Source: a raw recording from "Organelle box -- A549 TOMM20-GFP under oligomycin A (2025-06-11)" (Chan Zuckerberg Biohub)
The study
Live, uninfected A549 human lung adenocarcinoma cells, endogenously GFP-tagged at TOMM20 (mitochondrial outer membrane), were given oligomycin A (0.5 or 5 µM), which blocks mitochondrial ATP synthase, or the vehicle DMSO. Imaging on a spinning-disk confocal began 3 h or 21 h after treatment, with nine fields per condition.

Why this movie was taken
It is one field of well 04, a vehicle control given DMSO 3 h before the first frame, for comparison with the oligomycin wells. Four panels show the same field: top left, TOMM20-GFP; top right, brightfield, one plane; bottom left, nuclear stain; bottom right, merge with GFP green and nuclei magenta. There are only 3 frames, at 3, 4 and 5 h after treatment; 0.349 µm per pixel. GFP is a maximum projection that may not span the full cell depth. Fluorescence is reduced in size, with fixed contrast and gamma 0.7; the brightest parts can saturate. Bleaching, drift and focus are uncorrected. Cells can move, divide or detach unseen between frames. The field was not chosen for what it shows.

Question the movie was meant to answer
In vehicle-treated cells, what do the mitochondrial network, nuclei and cell shapes look like, and do they change between 3 and 5 h?

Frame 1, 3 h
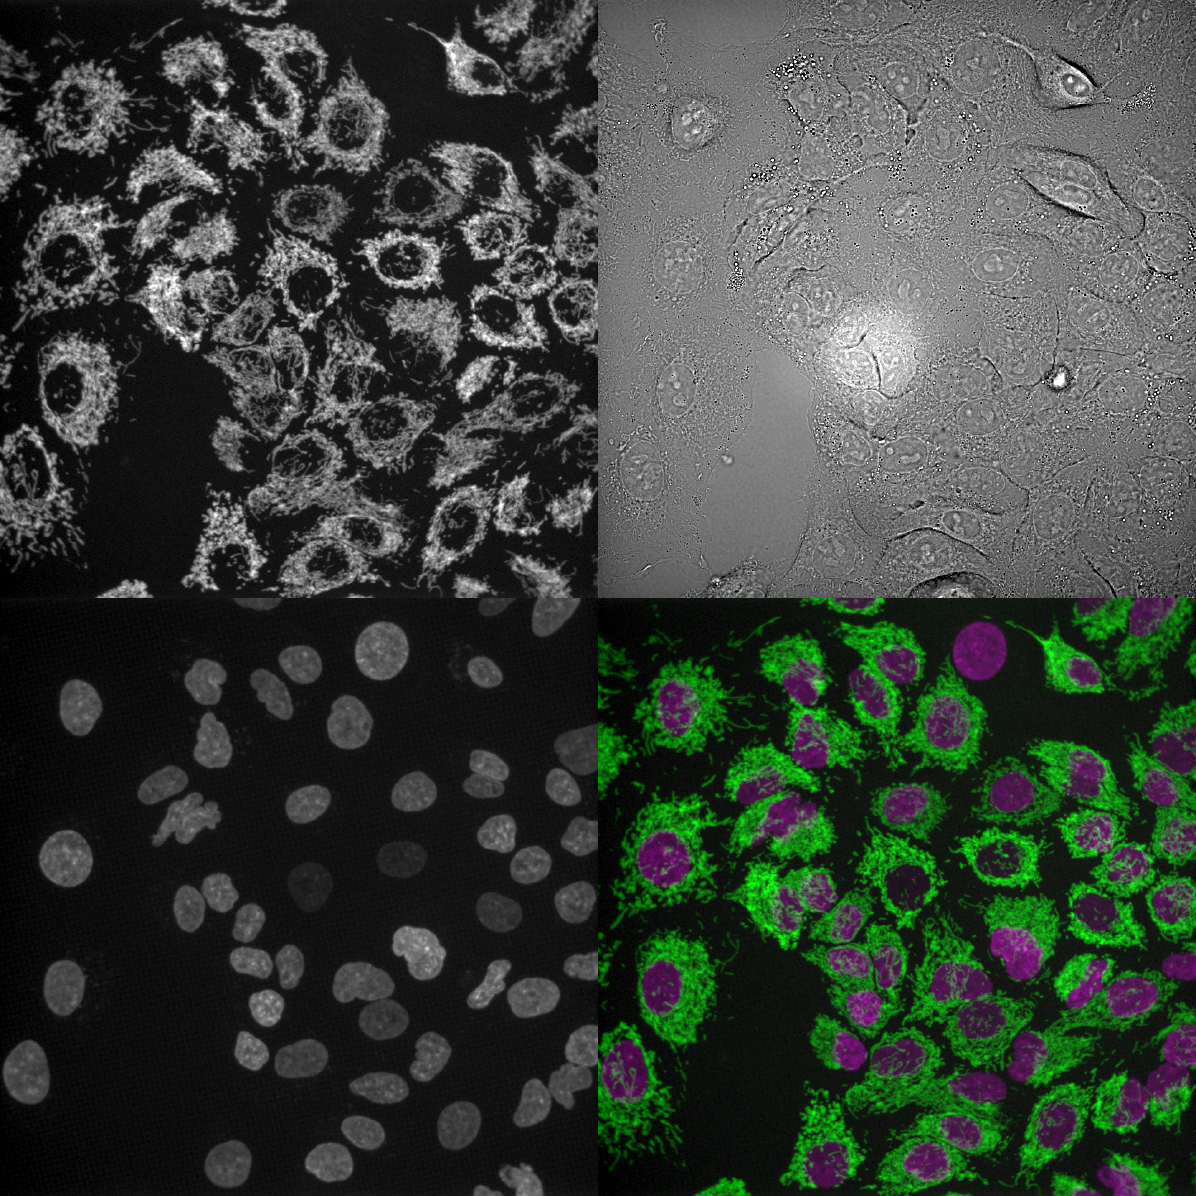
These A549 cells run two ATP supplies: glycolysis in the cytosol, and mitochondrial respiration, whose proton gradient drives ATP synthase. Oligomycin blocks that enzyme, and in human fibroblasts blocking it fragments the network (PMC11089353), shifting the balance from fusion toward DRP1-driven fission. This well received only DMSO, so it sets the baseline. TOMM20, an import receptor on the outer membrane, outlines mitochondrial shape and distribution but does not report ATP output or membrane potential.

At 3 h the cells look well spread and most keep an extended mitochondrial network. Threads crowd around each nucleus and loosen toward the edge, where the broad cells beside the open gap hold separate short tubules and rods. One triangular cell at the gap already holds round, swollen-looking mitochondria, so the starting state is mixed. Overlap in the projection hides how connected the dense perinuclear part is.

Most nuclei are smooth ovals with clear nucleoli in brightfield. A few are lobed, including two that lie pressed side by side between separate mitochondrial masses, and one on the right is narrow and creased, so irregular nuclei occur here without oligomycin. No condensed mitotic chromosomes are evident. Three nuclei stain only a third to a half as strongly as the typical one, perhaps from differing dye uptake or efflux. One large round nucleus belongs to a flat cell without detectable TOMM20-GFP, probably one that does not express the tag. A slender cell near the top has a compact body and long process, suggesting partial retraction or migration.

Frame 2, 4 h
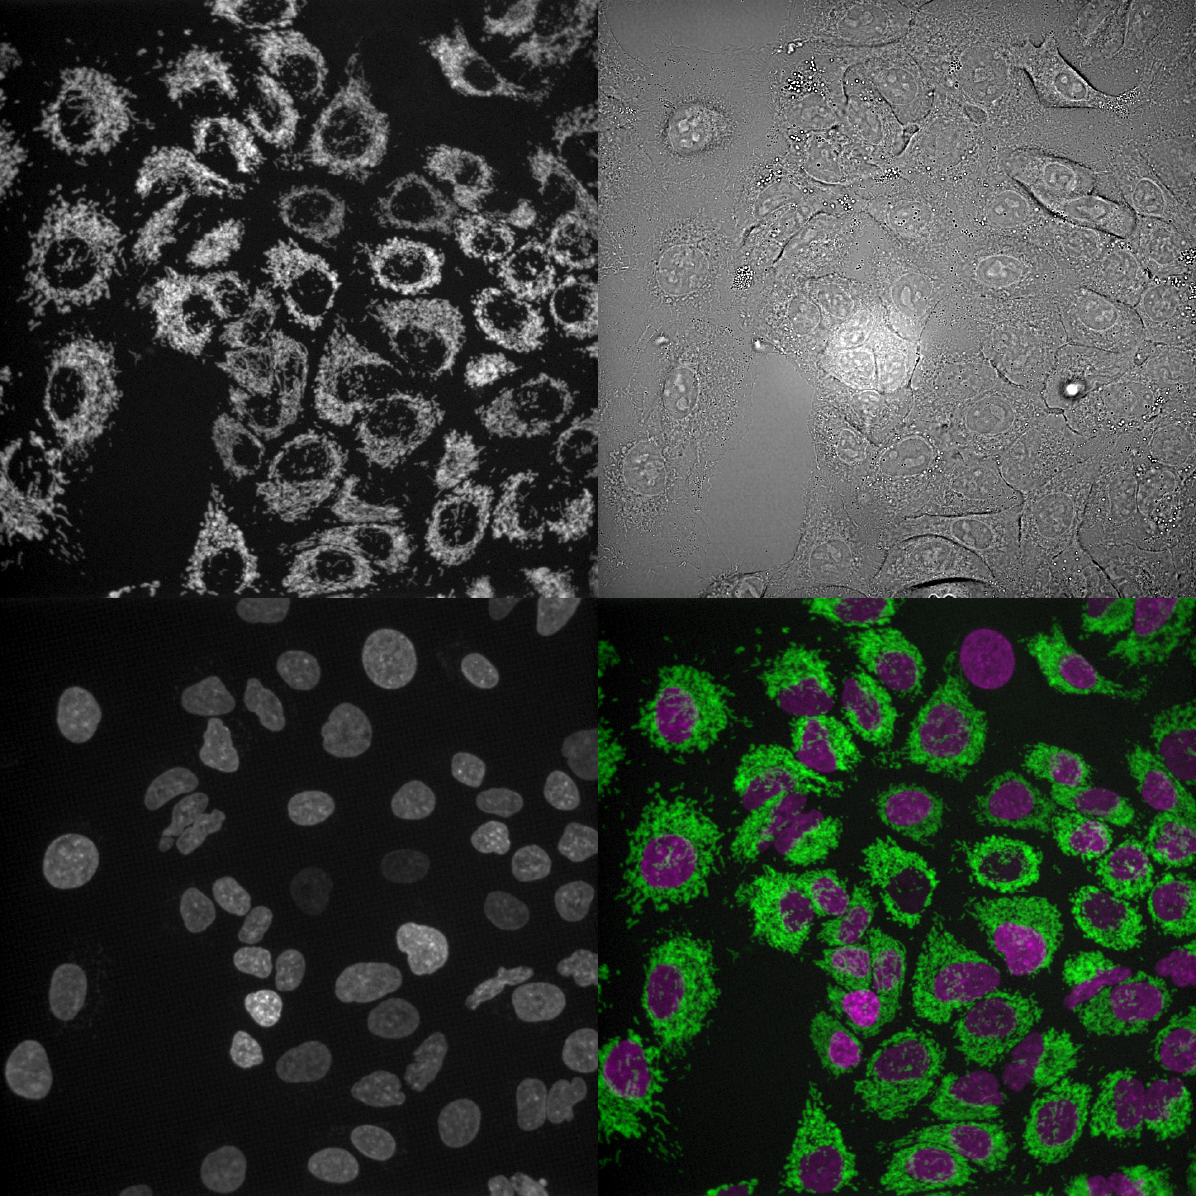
The vehicle-treated cells now carry shorter mitochondria: many threads seen at 3 h have given way to rods and dots, especially in the ring-shaped networks around nuclei. A few crowded cells beside the gap keep long filaments, so the response varies between cells. Fission outpacing fusion is the likely cause. With no oligomycin present, light exposure, handling or DMSO could be responsible. Focus is a little softer, but blur alone would merge threads rather than divide them into distinct short rods. This baseline is therefore not static, and fragmentation alone would not prove ATP synthase block.

The cells remain attached and motile. The slender cell has pulled in its long process and spread that end into a broader, angular front. On the right, two nuclei that lay within one spindle-shaped outline have moved apart, each now in its own cell body, so two overlapping cells have probably slid past each other. The creased nucleus nearby is drawn out longer beside its compact mitochondrial mass, as if squeezed by its neighbour.

Nuclear staining is mostly steady. One small nucleus beside the gap stains about 1.4 times brighter without shrinking, which favours more bound dye over chromatin compaction. A lobed nucleus at the field edge has a small round DNA body beside it, perhaps a micronucleus or a shed bleb. No mitotic figure is clear.

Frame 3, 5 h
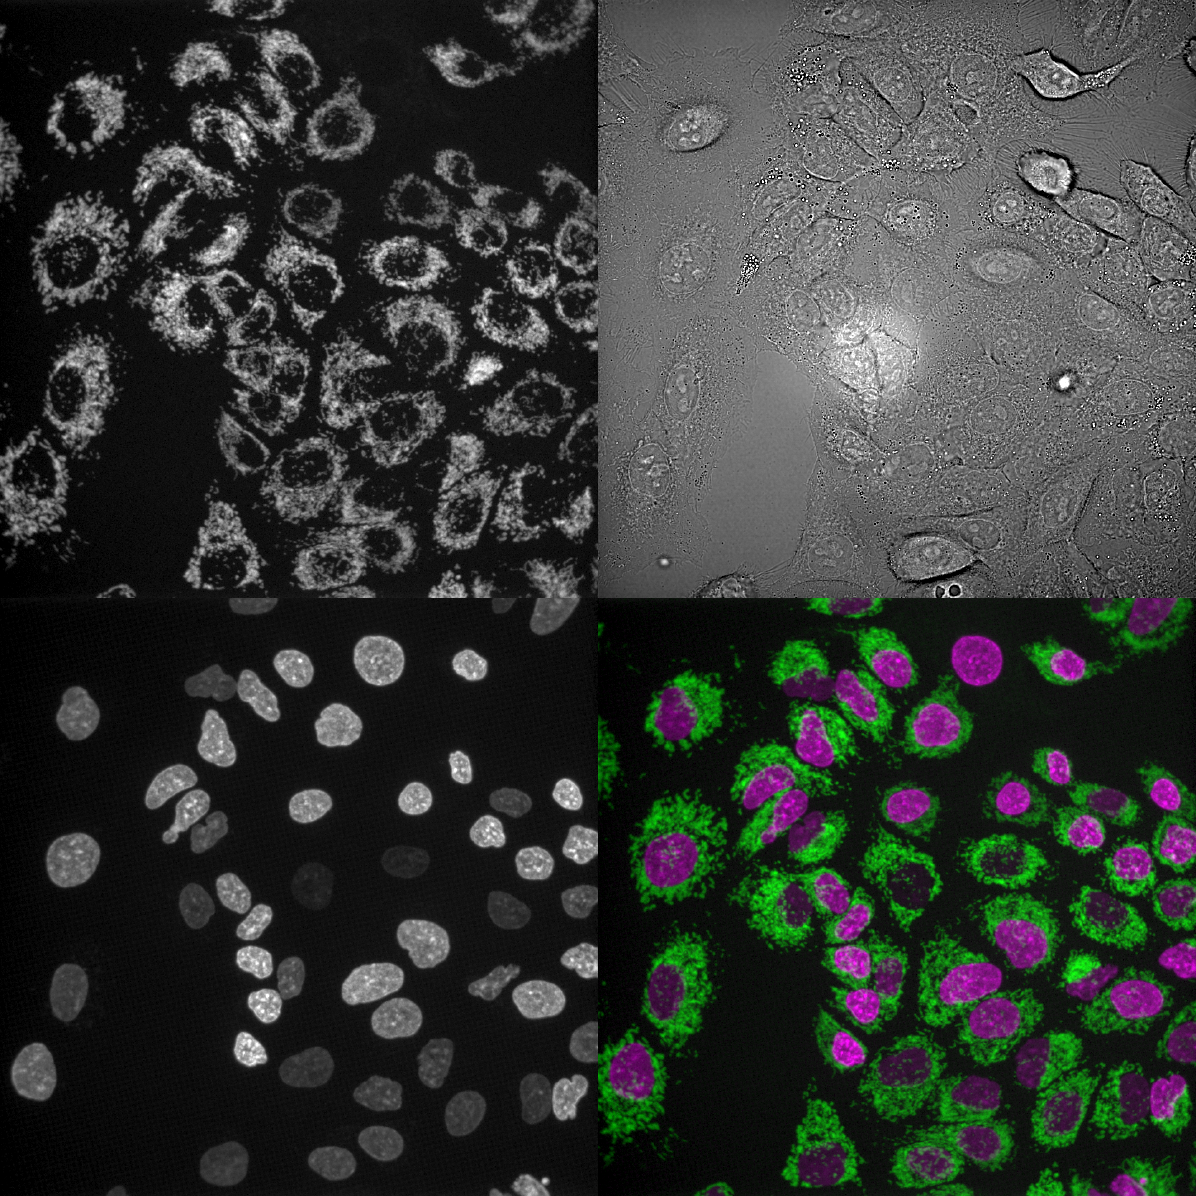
About half of this vehicle-treated population now binds much more nuclear dye, and some cells also contract, but the two responses do not always coincide. Of 43 nuclei followed, 22 brighten between about 1.6 and 2.9 times while most of the rest hold steady or dim slightly, so neighbours diverge sharply. Summed staining per bright nucleus roughly doubles. Most of these nuclei shrink by less than a tenth, no more than the dim ones, so compaction alone cannot explain the gain; easier dye entry or weaker efflux is more likely. Six shrink by over 15% and the chromatin looks coarser, so some compaction may be added. The large TOMM20-negative nucleus brightens by nearly 90% and shrinks by about a fifth.

In A549 cells an ABCG2-rich, dye-exporting group makes up only about 6% (PMC6000669). That could fit the three nuclei that were weak throughout, but not the whole dim half, most of which stained normally before.

The slender cell retracts again, now with its tapered process at the opposite end. Several cells on the upper right round up or narrow, leaving fine retraction fibres, and their mitochondria draw in around smaller nuclei. One cell near the lower edge and one broad cell at the upper left also contract, yet their nuclei hardly brighten, while flat cells in the middle brighten without rounding. Of the two cells that separated, one rounds and brightens and the other stays spread and dim.

The network remains mostly short rods and dots, and the crowded cells beside the gap that had kept filaments now shorten too. Mild stress, perhaps from light acting on the DNA dye, would fit all this. No clear mitosis is visible, and no widespread nuclear break-up, though the small DNA body at the field edge persists.

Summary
A549 cells continually remodel their mitochondria by fusion and fission while the cytoskeleton spreads or retracts the cell around them. TOMM20-GFP outlines these outer membranes but does not report ATP synthesis. At 3 h, most of these DMSO-treated cells were spread, with long mitochondrial threads dense near the nucleus and looser at the edge. By 4 h, many networks had become short rods and dots, although a few crowded cells kept filaments. Fission outpacing fusion is the likely cause; slight defocus does not explain it. At 5 h even those cells had shortened, and several cells on the upper right narrowed or rounded, leaving retraction fibres and drawing mitochondria inward. About half of the nuclei (22 of 43 followed) bound roughly twice as much dye, mostly without unusual shrinkage, while the others stayed dim. The slender cell retracted, spread and retracted again. The cells mostly stayed attached, without clear mitosis or widespread nuclear break-up. Mild stress, probably from imaging light, is the best common explanation but is unproven.

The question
This movie answers partly. In this field, vehicle-treated cells begin with mostly extended networks, mostly oval nuclei and well-spread bodies (3 h), and all three features change. Mitochondria shorten mainly between 3 and 4 h and do not recover; nuclear staining and contraction change mainly between 4 and 5 h. The large cells left of the gap keep much of their shape, so the change is uneven. Other vehicle fields of this well show the same sequence, some more strongly, and in a field given DMSO 21 h beforehand some nuclei also brighten at the third time point, with little rounding. The brightening therefore follows the imaging series more than the time in DMSO. Three hourly frames show no individual fission events, and uncorrected focus limits length estimates. In one 5 µM oligomycin field the mitochondria are already dots at 3 h, so the first frame separates the conditions best; later fragmentation needs time-matched vehicle fields.

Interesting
First, nuclear staining jumps selectively at 5 h. Neighbours diverge, including the pair that overlapped at 3 h, while many nuclei in the lower part of the field stay dim. Because summed staining doubles and bright nuclei shrink no more than dim ones, more bound dye is likelier than compaction alone. ABCG2 efflux marks only about 6% of A549 cells in one study (PMC6000669), so it could explain the few always-weak nuclei but not the dim half. An ABCG2 inhibitor, a fixed-cell DNA stain and a membrane-integrity dye would help separate these.

Second, light dose may set where stress appears. The upper-right corner, where cells round most, is also covered by a neighbouring field, so those cells were probably exposed twice per time point; all four nuclei followed there brightened, against 18 of 40 elsewhere. Four is too few to decide, but in another pair of overlapping vehicle fields 15 of 23 nuclei in the shared area of one brightened, against 2 of 14 outside it. DNA dyes can be toxic under imaging light in other cells (PMC10509460). Mitochondrial shortening precedes both changes and could be an early sign. Comparing unimaged wells, lower light doses and dye-free wells, with or without DRP1 knockdown, would test it.

Third, the large round nucleus lacking detectable TOMM20-GFP brightens while shrinking by about a fifth. Its cell may be an unedited or silenced, possibly polyploid member of the population. The missing signal is clear, but ploidy is a guess. TOMM20 antibody staining, genotyping and DNA-content measurement would test this, and its response suggests that tag expression is not required for brightening.

